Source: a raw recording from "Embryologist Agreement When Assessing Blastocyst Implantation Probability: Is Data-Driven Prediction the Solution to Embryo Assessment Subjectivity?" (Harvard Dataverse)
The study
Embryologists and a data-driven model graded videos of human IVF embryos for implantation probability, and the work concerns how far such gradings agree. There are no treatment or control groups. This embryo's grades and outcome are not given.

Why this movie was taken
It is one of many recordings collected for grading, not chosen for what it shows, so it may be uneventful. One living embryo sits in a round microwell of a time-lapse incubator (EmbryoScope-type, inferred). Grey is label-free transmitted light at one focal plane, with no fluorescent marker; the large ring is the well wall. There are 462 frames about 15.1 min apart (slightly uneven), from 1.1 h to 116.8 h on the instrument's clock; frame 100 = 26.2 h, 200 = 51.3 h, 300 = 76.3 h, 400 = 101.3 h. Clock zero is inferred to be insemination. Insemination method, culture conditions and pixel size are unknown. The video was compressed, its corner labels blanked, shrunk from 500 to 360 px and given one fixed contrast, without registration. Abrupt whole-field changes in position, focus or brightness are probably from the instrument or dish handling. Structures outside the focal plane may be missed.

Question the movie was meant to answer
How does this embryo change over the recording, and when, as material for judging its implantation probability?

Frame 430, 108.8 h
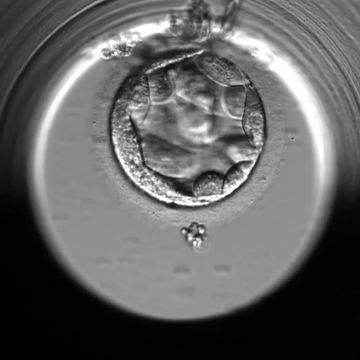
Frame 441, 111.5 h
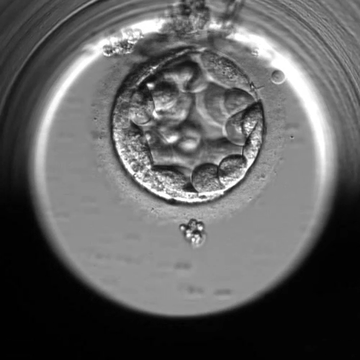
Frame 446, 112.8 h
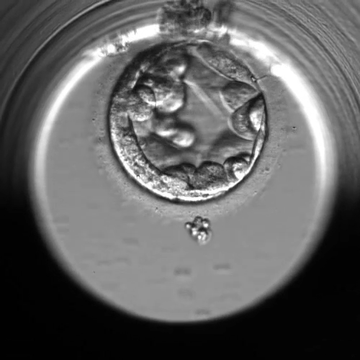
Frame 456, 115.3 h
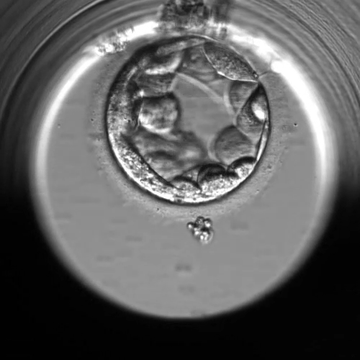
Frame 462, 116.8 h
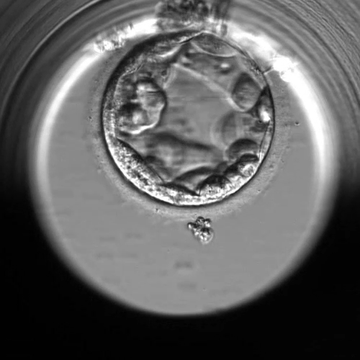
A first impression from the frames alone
A vesicle outside the zona enlarges just before an abrupt contraction and stays linked to the embryo afterwards. Frames and notes: a small round vesicle is present at 110.0 h and is larger at 111.5 h. The notes place its growth before and up to the fall in diameter at 110.5 to 110.8 h. At 112.8 to 115.3 h a line still points to the now bright vesicle at the well wall. Inference: pressure may extrude cytoplasm or fluid through a narrow opening, and the same local weakness may release blastocoel fluid. The order supports a link but does not prove one. This could be an early, failed hatching-like event.

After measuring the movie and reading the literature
Embryo squeezes a bubble through its shell
In 2 of 4 embryos watched, material appeared outside the shell as the embryo swelled, and the embryo shrank some time later, but 2 of the 4 clear shrinkings happened with no bubble in view, so the bubble is not shown to cause the shrinking.

The tests that would settle cause could not be run: no membrane dye, no blastocoel tracer, one focal plane, four of 143 recordings. One test came out against my first reading: no needle track is visible at 2 o'clock in any of 12 frames from 1 to 428.

Late on day five this expanding blastocyst puts something through its shell. A short spike enters the zona from about frames 427-430, beside a junction between two trophectoderm cells. Nothing lies outside at 434; at 435 (110.0 h) there is a vesicle about 10 px wide, reaching about 14 px by 438. A thin thread reaches it in 436 and from 443 onward. Its later brightness is wall glare. No frames repeat, so the sudden appearance is not a splice.

Width peaks at 165-166 px at 436-437, falls to 156 at 438 and 154 at 439, and passes its peak by 450: a weak contraction about 0.75 h after the vesicle is seen. The vesicle is only about 0.4% of the lost volume, so it is not the lost fluid. More material emerges at 458-462 at greater width, without a contraction in the hour left.

Two of four embryos show external material followed by a contraction. In ISLI_394 a knob appears at 437 and a large collapse comes at 455 to 456, with strands pointing to the site. But of four clear contractions in these two embryos, two (ISLI 408-409, 415-416) had no vesicle, and the two lags are 0.75 and about 4.75 h. FURP_608 changes by only about 2%, too little to count either way. HCUI_76 has a channel-like mark but no expansion.

The best reading is embryo-derived material pushed through a narrow passage as the zona is stretched. The thread, spike and order are seen; pressure, content and the passage's origin are inferred. An ICSI track is possible but no longer the favoured certainty. That the opening causes the contraction is not supported, and 'failed hatching' goes too far, since the movie ends with the embryo still expanding.

The nearest paper opened is in mouse (PMC5911372): cytoplasm or a few cells leave by a small zona breach without hatching there. What is left as new is two untreated human examples with a contraction afterwards. A 1996 paper on trophectoderm projections, seen only as a citation, may already cover the structure. The dataset record does not mention it; the source paper was not available.

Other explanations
1. The opening or bleb triggers the contraction (about 0.12). For: vesicle came first in 2 of 2 embryos with a vesicle; ISLI strands point to the site. Against: lags 0.75 h and about 4.75 h; 2 of 4 clear contractions had no vesicle; the third bout of extrusion (main, 458-462) had no contraction, but only 1 h remained; vesicle is about 0.4% of lost volume.
2. Order is coincidence or both follow from expansion (about 0.8, the default with 2 pairs). Seen: both occur near greatest width. Untested: pressure itself.
3. Bleb from a leftover cumulus cell (about 0.15). For: cumulus remnants bleb elsewhere in this movie, and a retained cell process might form the thread. Against: no cell at that site beforehand; embryo-side spike first.
4. Floating debris or image artefact (under 0.05). Against: persistent, in register with the thread, no repeated frames, second embryo similar.

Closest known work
PMC5911372 (passages opened), the nearest opened: mouse. Cytoplasm came out through the zona breach of fertilized embryos in water, and some trophectoderm cells came out through a drilled 5 µm breach although the embryo then hatched elsewhere. Same: embryonic material leaves by a small hole without hatching there. Differs: mouse, hypotonic shock or drilled hole, no contraction reported in the passages read. Left as new here: two untreated human embryos with external material before a contraction, one with a visible thread.
PMC10546075 (passages opened): human spontaneous collapse, pooled incidence 37.0%, mechanism unclear; no external vesicle in the passages read.
PMC6993169 (passages opened): human collapse; cites Gonzales et al. 1996 on trophectoderm projections in bovine, equine and human blastocysts. That paper was not opened; by title it may already describe this structure, so it is a lead that limits any novelty claim.
PMC6993166, PMC11247853 (abstracts in search only): contractions and ploidy.

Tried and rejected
Polar edge tracing was thrown off by the lower cumulus clump (false dips at 445-446); horizontal width replaced it. Vesicle fits failed in glare. ISLI automatic sizes drop out at 445-447 and 452 and follow the zona after 456, so the late collapse is judged by eye. FURP: area size was insensitive and chord size noisy, with about 2% change; my earlier claim that FURP contracts without a vesicle is withdrawn as a firm counterexample. Joint movement at 444-446 is not proof of tethering, because a debris speck also moved about 9 px. The dark zona mark at 6 o'clock is present from frame 1 at another site. ICSI track searched for at 2 o'clock in 12 frames: not seen.

